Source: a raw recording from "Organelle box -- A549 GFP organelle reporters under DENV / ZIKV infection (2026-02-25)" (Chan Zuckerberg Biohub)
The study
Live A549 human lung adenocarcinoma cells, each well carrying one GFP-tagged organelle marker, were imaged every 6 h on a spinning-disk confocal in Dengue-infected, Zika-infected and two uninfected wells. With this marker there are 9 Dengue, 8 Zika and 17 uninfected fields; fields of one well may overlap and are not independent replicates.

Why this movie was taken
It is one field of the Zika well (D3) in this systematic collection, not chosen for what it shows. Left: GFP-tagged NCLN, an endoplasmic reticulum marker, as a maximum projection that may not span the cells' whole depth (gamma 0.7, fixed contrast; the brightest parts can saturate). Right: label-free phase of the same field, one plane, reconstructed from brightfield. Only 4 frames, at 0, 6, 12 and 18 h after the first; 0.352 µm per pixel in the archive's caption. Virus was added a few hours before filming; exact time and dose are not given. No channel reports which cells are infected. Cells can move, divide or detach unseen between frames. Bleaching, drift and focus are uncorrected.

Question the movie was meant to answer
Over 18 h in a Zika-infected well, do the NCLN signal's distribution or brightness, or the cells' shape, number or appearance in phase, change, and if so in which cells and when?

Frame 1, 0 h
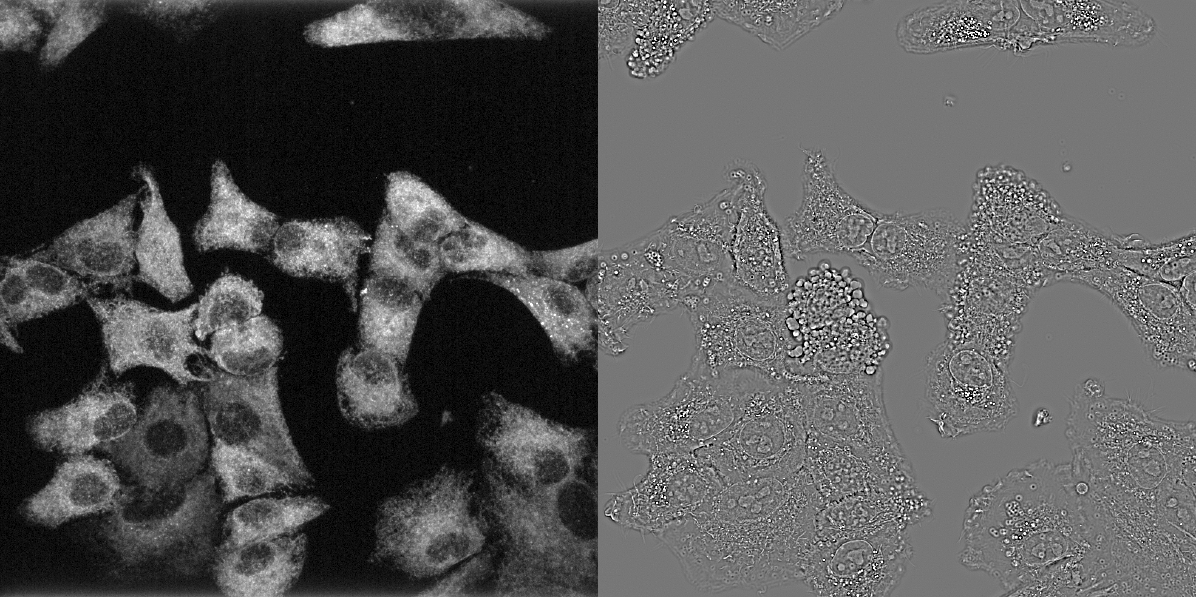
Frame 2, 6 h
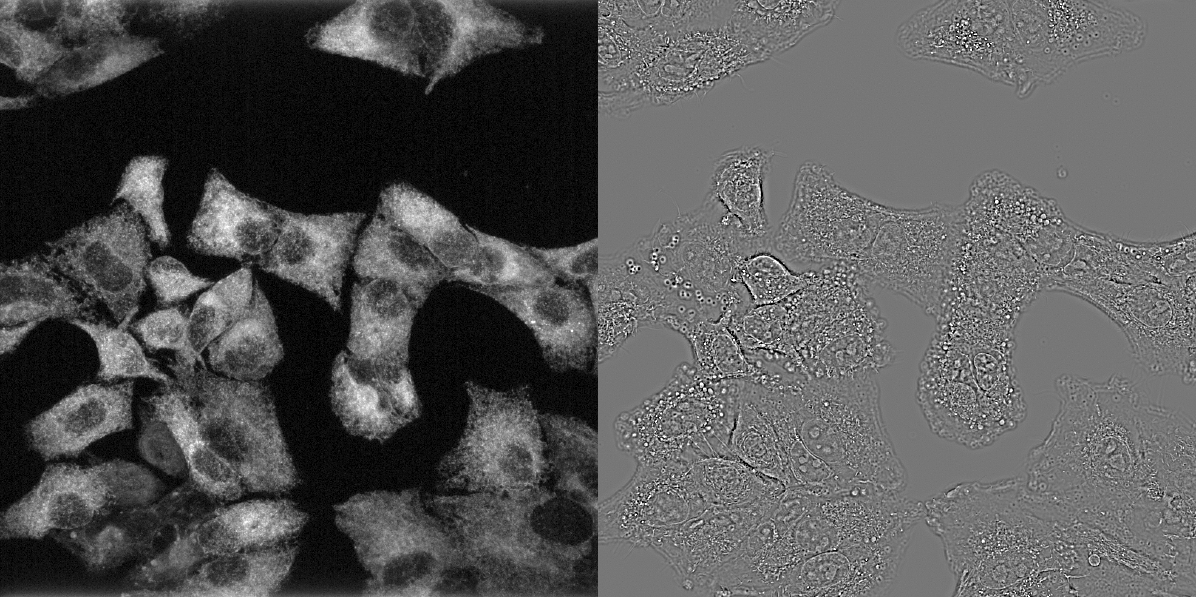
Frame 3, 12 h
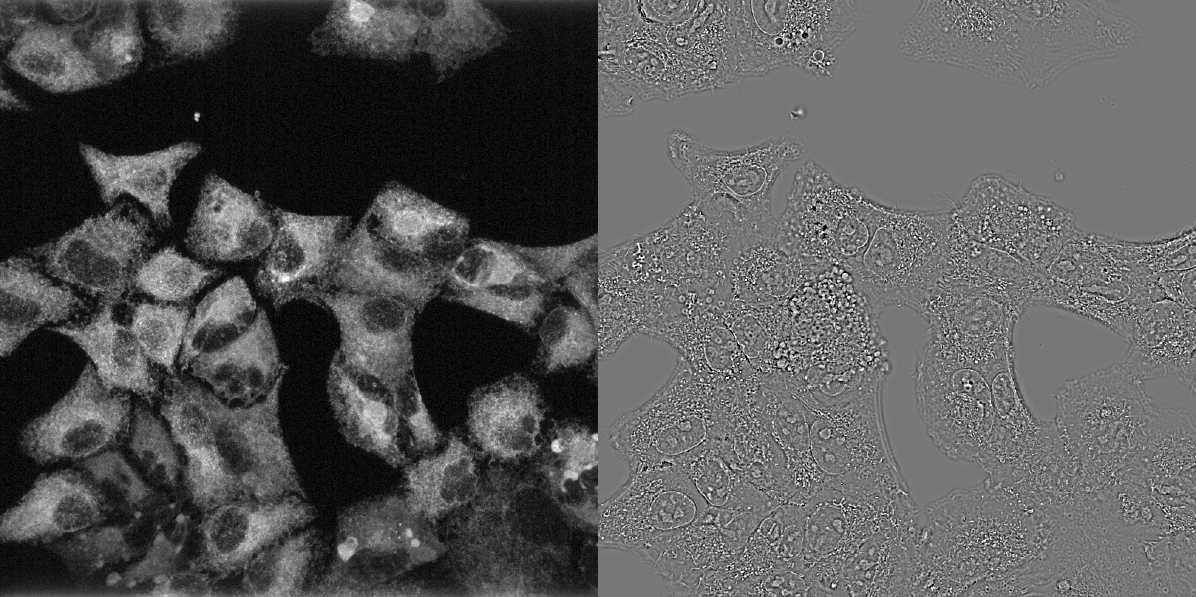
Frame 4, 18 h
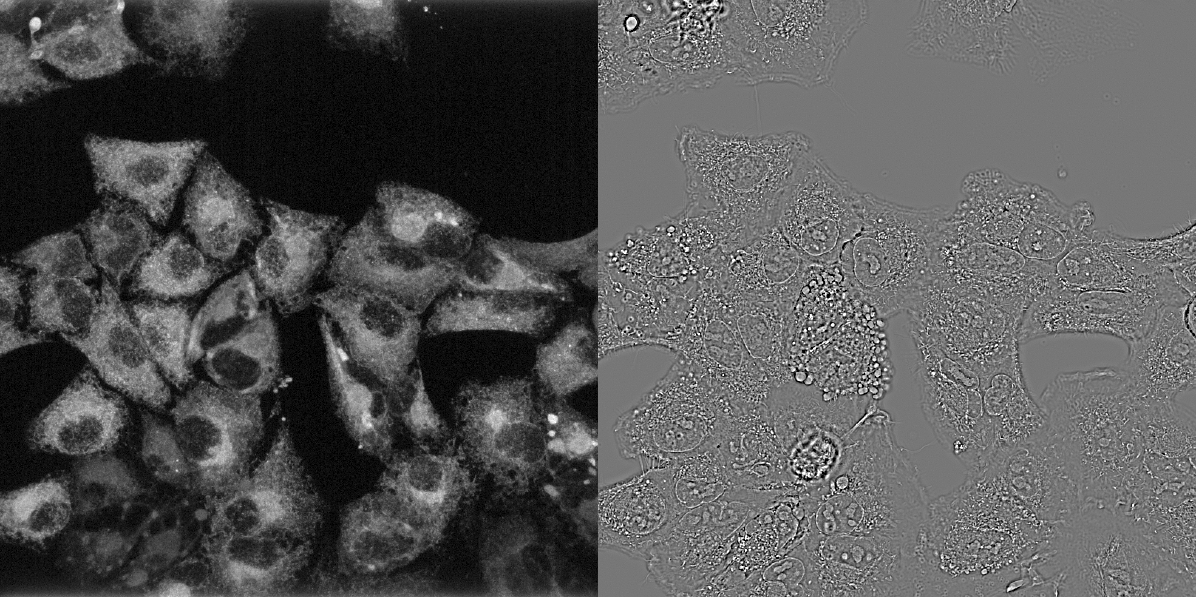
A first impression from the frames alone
The ER of several cells packs into smooth, bounded masses beside the nucleus while an outer network persists. NCLN in these cells separates into a compact, almost textureless patch against the nucleus and a sparser reticulum outside it. Other cells in the same frames stay evenly reticular. Earlier notes report no comparable smooth masses in four uninfected fields. Zika-induced perinuclear membrane compartments are known in other cells, so this is a plausible infection effect. Here it is cell-selective and infection is unmarked. A Golgi or centrosomal organelle crowding the ER, or ordered membrane stacks induced by the GFP tag, could look similar.

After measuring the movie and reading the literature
Cell membranes pack beside nucleus in Zika-infected well
In some cells of the Zika and Dengue wells the endoplasmic reticulum gathers into a bright, compact mass beside the nucleus, which looks like the known virus replication compartment, but no stain shows that these cells are infected and an automatic measure did not cleanly separate them from uninfected cells.

First, what is missing. No channel marks infected cells, so that the masses are viral compartments cannot be tested here. The automatic test that could be run did not cleanly support the contrast with uninfected cells: a fixed rule flagged 41 of 428 bright peaks in three infected movies and 24 of 451 in three uninfected ones at 12 and 18 h, and this movie (5 of 125) scored below two uninfected movies. The rule also drops about half of the masses I can see, so it is weak in both directions.

What is seen: in 4 cells of this field at 12 and 18 h, with 2 softer cells at 18 h, NCLN forms a compact bright mass beside the nucleus, 38-147 µm2 and 2.0-3.2 times brighter than its surround, while a sparser network persists outside. The free-end pair has one by 6 h. The masses are smooth, but bright patches in uninfected cells measure equally smooth, so texture is not a signature. Brightness ratio and edge step are higher in masses chosen by eye, with overlap.

By eye the form follows the infected wells: 13 of 36 infected crops, about 10 distinct cells in 3 of 3 movies, against 0 of 36 crops in 3 uninfected movies; adding probable cases, 23 against 1. I had already seen the movies, and each virus has one well, so this is suggestive.

Could the imaging produce it? Saturation is negligible and gamma was undone before measurement. A maximum projection does brighten thick or rounded regions and probably explains many uninfected hits. It does not easily explain an outlined body with resolved network around it in a spread cell, but without z-slices this stays a judgement. Frames 6 h apart show that the masses appear in followed groups, not how they assemble.

The best explanation is the flavivirus replication compartment. The nearest paper opened, PMC10754076, shows live, in Zika-infected HeLa cells, ER becoming sparser outside and concentrating into perinuclear bodies of 50-300 µm2 that hold viral RNA. PMC8699624 gives the same body beside the nucleus at 12-24 h, though it puts mature Dengue forms at 48 h, later than here. PMC13288479 reports one-sided clusters with ER in A549.

The record reports no result and no paper was found. The phenomenon is known; only the NCLN reporter was not found in print. The claim covers the counted cells of three infected fields and no wider group.

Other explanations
1. Ordinary perinuclear ER, cell thickness or rounding in a maximum projection: about 10%. It certainly yields bright patches with similar texture and many rule hits in uninfected cells. Against it for the clearest masses: higher contrast, outlined form and resolved outer network, judged by eye.
2. Aggresome or stress-driven ER compaction without being a replication compartment: about 5%; overlaps the main reading, since a check treats the two as one structure.
3. Well, position or medium effect in C3 and D3: about 3%; not excluded.
4. GFP-tag-induced ordered ER: about 1-2%; uninfected wells carry the same reporter without definite masses by eye.
5. Golgi or centrosome crowding the ER: not testable with this marker; published viroplasms also surround the centrosome.

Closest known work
Nearest: PMC10754076 (opened, passages read). Same: live ER imaging of Zika-infected HeLa cells; sparser ER and bright, dense perinuclear main replication compartments of 50-300 µm2, rising from 16 h post infection, with dsRNA and NS proteins; Dengue too. Differs: HeLa, RR-mNeonGreen, super-resolution, infection proven.
PMC13288479 (opened, passages read). Same: A549; replication vesicles and calnexin-marked ER cluster on one side of the nucleus. Differs: passages read rest on fixed staining, and the calnexin figure is West Nile virus.
PMC8699624 (opened, passages read). Same: ER condenses into a toroidal or spherical body beside the nucleus, 23% of infected cells at 12 h and 79% at 24 h. Differs: SNB19; DENV2 mature forms appear at 48 h, later than the Dengue masses seen here.
PMC13517270 (opened, passages read). Same: ER-recruiting compartment beside the nucleus. Differs: SNB-19, HEK293T, NS3 alone.
PMC9640912 (opened, passages read). Same: live perinuclear ER signal rises with Dengue, not mock. Differs: U2OS.
Left as new: only NCLN-GFP as the live reporter; no NCLN-flavivirus paper was found.

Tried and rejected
Three automatic attempts failed to give a specific detector. A check: 12-36 hits per frame in all conditions. A check: ratio p90 at 18 h 1.96, 2.35, 2.09 infected against 1.77, 1.76, 1.54 uninfected, a weak shift; hit counts overlap. A check: fixed rule, 41/428 infected against 24/451 uninfected peaks at 12 and 18 h, main movie 5/125 below uninfected1_5 12/162 and uninfected2_0 8/137. My earlier argument that below-noise texture marks the masses is withdrawn: uninfected patches show it too. The rule also missed visible masses, because regions that leak past its radius are dropped (46% of definite crops leaked), so it is a poor positive control and its low count in the main movie is not proof of absence. Fisher tests on crops are not used: cells repeat and share wells. Phase counterpart looked for, not seen.

